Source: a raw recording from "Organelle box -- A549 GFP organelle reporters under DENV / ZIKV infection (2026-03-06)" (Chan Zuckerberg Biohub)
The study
Live A549 human lung adenocarcinoma cells, each well carrying one GFP-tagged organelle marker, were imaged in 3D on a spinning-disk confocal in two uninfected wells, a Dengue-infected well and a Zika-infected well.

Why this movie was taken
It is one of nine Dengue fields with this marker, all from well C3; fields may overlap and are not independent replicates. The collection also has nine Zika fields (well D3) and 17 uninfected fields (wells A3, B3). It was not chosen for what it shows and may be uneventful. Left: GFP-tagged VPS35, a marker for retromer/endosomes, as a maximum projection that may not span the cells' whole depth, at gamma 0.7 and fixed contrast; the brightest parts can saturate. Right: label-free phase reconstructed from brightfield, one plane. No channel reports which cells are infected. There are four frames, 0, 6, 12 and 18 h after the first; filming began a few hours after virus was added, dose not given. Scale 0.353 µm per pixel. Cells can move, divide or detach unseen between frames. Bleaching, drift and focus are uncorrected.

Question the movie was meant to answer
In a Dengue-exposed well, do the VPS35 signal and the cells' appearance change over 18 h, and if so how, compared with uninfected and Zika wells?

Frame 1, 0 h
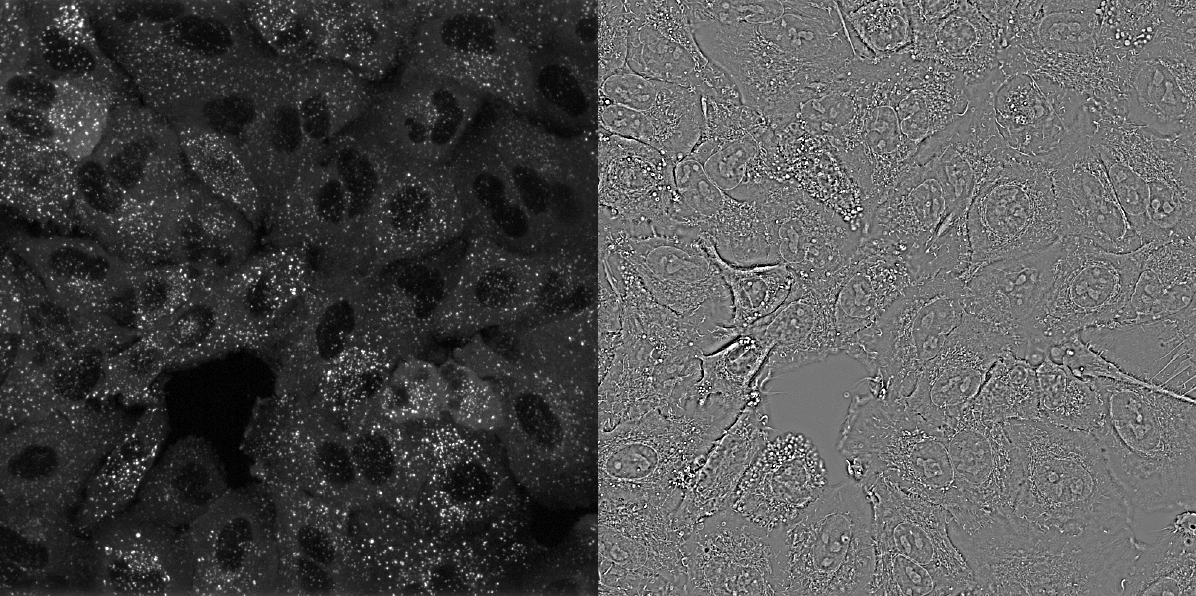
These A549 cells sort cargo through retromer, a VPS35-VPS26-VPS29 trimer that Rab7 and sorting nexins recruit from the cytosol onto endosomes. There it rescues receptors and transporters from lysosomal degradation and sends them to the Golgi or cell surface. Dengue virus enters by endocytosis, fuses from acidified endosomes and then replicates on ER membranes. Filming began hours after virus was added, so much of the first entry has probably passed; the series asks whether retromer endosomes and cell condition change as any infection proceeds.

At this point the cells form a nearly confluent, mostly well-spread sheet with one prominent gap, and most show intact nuclei with nucleoli in phase. VPS35 occupies both expected pools: a diffuse cytosolic haze that spares the nuclei, and many small endosomal puncta scattered through the cytoplasm. The few puncta over nuclei probably lie above or below them, merged by the projection.

Cells already differ: some carry dense, bright puncta, while a few compact cells have a stronger haze, perhaps because they are thicker or express more marker. Beside the gap, one cell packed with round granules, possibly lipid droplets or vacuoles, has only dim, sparse VPS35, so most of those granules are not strongly retromer-coated. None of this variation identifies infected cells.

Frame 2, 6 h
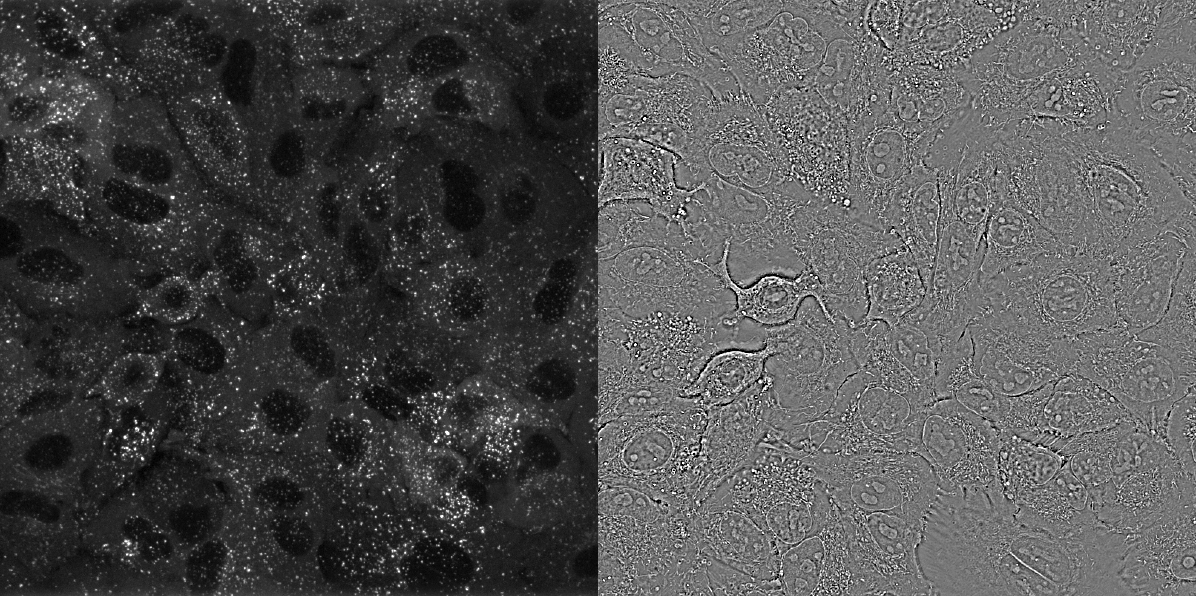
The epithelial sheet has closed its gap, an opening of about 1,000 µm² at 0 h, along with a smaller one at the margin: neighbouring cells have probably spread and crawled into the free space, as A549 cells do at open edges. VPS35-bearing cytoplasm and nuclei now occupy the former hole. Six hours is also long enough for unseen division to have contributed, and many cells have shifted too far to follow individually.

Retromer organisation has not changed in kind. VPS35 still divides between cytosolic haze and discrete puncta, with nearly the same number of puncta per area of cells and no sheet-wide enlargement or loss from endosomes. The densest-puncta patches are, as at 0 h, in the lower right and upper left of the sheet, so this looks more like persistent cell-to-cell variation than a new response. A narrow cell beside the former gap holds a compact group of bright puncta; an elongated, puncta-rich cell lay there at 0 h, so this may be the same cell with its endosomes gathered closer together.

Two compact cells left of centre, probably the pair that already had strongly refractile edges and, in one, branching processes at 0 h, remain contracted or poorly spread. They keep intact nuclei and perinuclear VPS35 puncta, arguing against death. A state already present at the first frame is not a response that began in this interval; crowding, ordinary motility or infection could each underlie it. The granule-packed cell by the old gap also persists, still dim in VPS35.

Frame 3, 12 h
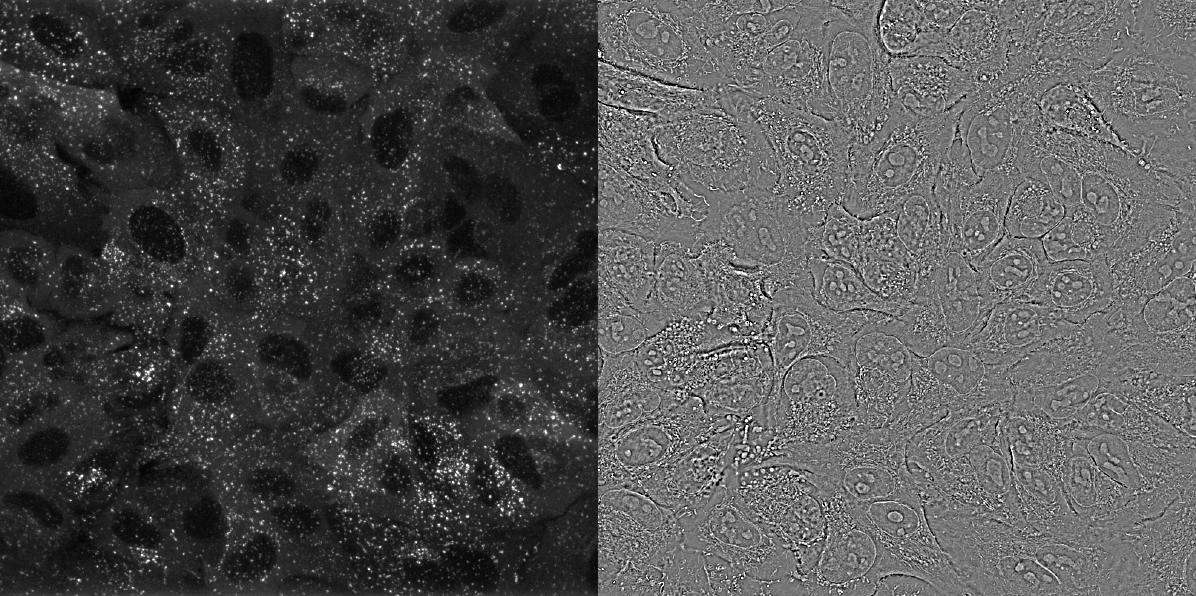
The sheet stays confluent and keeps rearranging, with no sheet-wide retromer response. VPS35 still forms small, separate endosomal puncta above a cytosolic haze, without general swelling, collapse around nuclei or loss to the cytosol. The densest-puncta cells remain clustered in the lower right, although their neighbours have shifted, while the patch at the upper left has thinned. Inheritance of marker level or endosome content by related cells could explain a lasting patch, but lineage was not followed.

The two compact, refractile cells left of centre are no longer recognisable. They may have respread, moved or detached, so the earlier reading of contraction rather than death remains untested. Sharp ridges and narrow VPS35-poor clefts run through their neighbourhood, somewhat more than at 6 h, suggesting overlapping or partly retracting cell edges. The granular cytoplasm there is not new: a granule-rich cell with little VPS35 already lay just left of the compact pair at 6 h, and the granule-packed cell by the old gap is still in place, dim in VPS35 and with an intact nucleus. Two compact groups of bright puncta lie among these left-hand cells, where one was evident at 6 h. Crowding and edge retraction fit this modest local disturbance; early damage from infection is possible but nothing here reports it. Most nuclei and nucleoli look intact, so widespread cell death is not evident.

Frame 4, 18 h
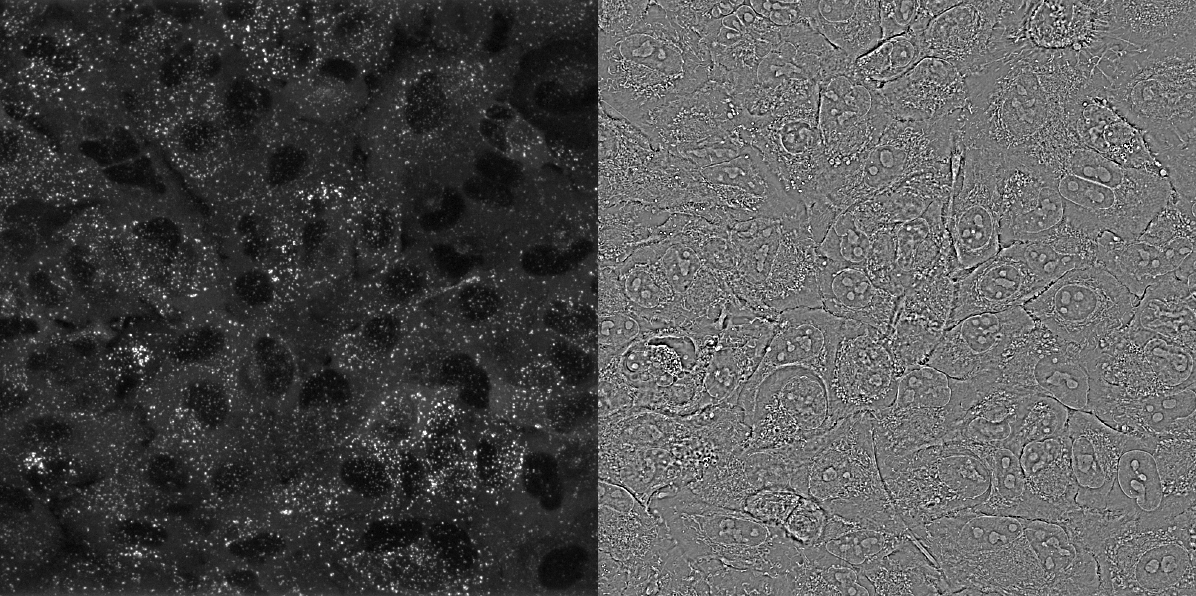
The sheet remains confluent, with mostly intact nuclei, and its retromer pool shows no general response by the end of filming. VPS35 still divides between cytosolic haze and small endosomal puncta, whose number per area of cells, size and share of the signal all match those at 0 h. The densest-puncta cells persist at the lower right. Such stability fits lasting differences in marker level or endosome content better than a spreading infection.

Left of centre, the narrow VPS35-poor clefts have become fewer, although some remain, some cells there are still granular and two compact VPS35 clusters persist. This partial recovery weakens the suggestion of early damage and favours transient crowding or edge retraction. Elsewhere, cells meet along long, straight ridges, probably overlapping or tensed borders. One thin VPS35-bearing line, roughly 20 to 25 µm long, follows the border of a well-spread cell, so it is more likely a cell edge than an endosomal tubule.

Two small adjoining cells near the bottom, sharing a straight border, may be recent daughters, but no division was captured. They sit about where the granule-packed, VPS35-poor cell lay at 12 h; that cell is no longer recognisable, and whether the pair came from it is unknown. Dengue may be replicating on ER membranes without visibly changing retromer, or few cells may be infected; without infection labelling this field cannot distinguish these.

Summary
A549 cells use retromer, of which VPS35 is a core subunit, to rescue cargo from lysosomal degradation and return it to the Golgi or cell surface. VPS35 exchanges between cytosol and endosomes, so a changed balance, or swollen or clustered endosomes, could signal disturbed sorting. At 0 h the cells formed a nearly confluent sheet with one prominent gap of about 1,000 µm² and a smaller one, and VPS35 appeared as cytosolic haze plus scattered puncta. By 6 h cells occupied both gaps, probably by spreading and crawling, perhaps helped by division. Two compact, refractile cells left of centre were present at 0 and 6 h and no longer recognisable at 12 h, when ridges and narrow VPS35-poor clefts were somewhat more extensive there. By 18 h the clefts were fewer, though some granular cells and compact VPS35 clusters remained. Elsewhere the cells rearranged with mostly intact nuclei, and retromer kept the same two-pool organisation. A patch of densely punctate cells persisted at the lower right in all four frames.

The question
Partly answered. In this field VPS35 does not change over 18 h: bright puncta stay at 22 to 24 per 1,000 µm² of cells, with steady haze, spot size and share of signal in puncta (about 7%). The same measures clearly register a simulated shift of 20% of the puncta signal into the haze, or enlarged puncta. One other Dengue field, two Zika fields and two uninfected fields show no common infection-linked trend: puncta density was about 16 to 19, 17 to 20 and 13 to 17 respectively, with similar spot sizes. This field is highest from its first frame, but it is also the most confluent, so that offset is not evidence of infection.

Cell appearance does change, but gap filling also proceeds in all five comparison fields, uninfected ones included, and granule-packed cells occur in both uninfected fields. The local contraction was present from the start and the clefts eased by 18 h. Widespread death is not evident here, although detached cells could be missed. The other Dengue field gained a few rounded, granular cells by 18 h, but one field cannot make that a Dengue effect. With infection unlabelled, one well per virus and few, unmatched fields, a subtle effect or a response in a few cells cannot be excluded.

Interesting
1. Densely punctate cells persist as a patch at the lower right from 0 to 18 h, while a second patch at the upper left thins after 6 h. Related cells may share marker level or endosome content. I am confident of the lower-right patch, but not that the same cells form it. Frequent imaging with lineage tracking, plus antibody staining for total VPS35 and EEA1, would test this.

2. Compact VPS35 clusters occur among the left-hand cells, one at 6 h and two at 12 and 18 h; an elongated puncta-rich cell lay near the first at 0 h. They could be endosomes gathered near the microtubule-organising centre, or simply thick, narrow cells merged by projection. Confidence is low, since similar dense groups exist elsewhere at 0 h. Full z-stacks with Rab7, pericentrin and Dengue NS3 or dsRNA staining would separate these.

3. A granule-packed cell beside the gap has dim, sparse VPS35 at 0, 6 and 12 h. Its granules may be lipid droplets, which increase in Dengue-infected BHK cells (PMC2760139), or vacuoles. Similar granule-packed cells in uninfected wells, present from 0 h, show that infection is not needed to produce this look. I am fairly sure of the mismatch but not of granule identity. BODIPY and LAMP1 staining with an infection label, in infected and uninfected wells, would test it.

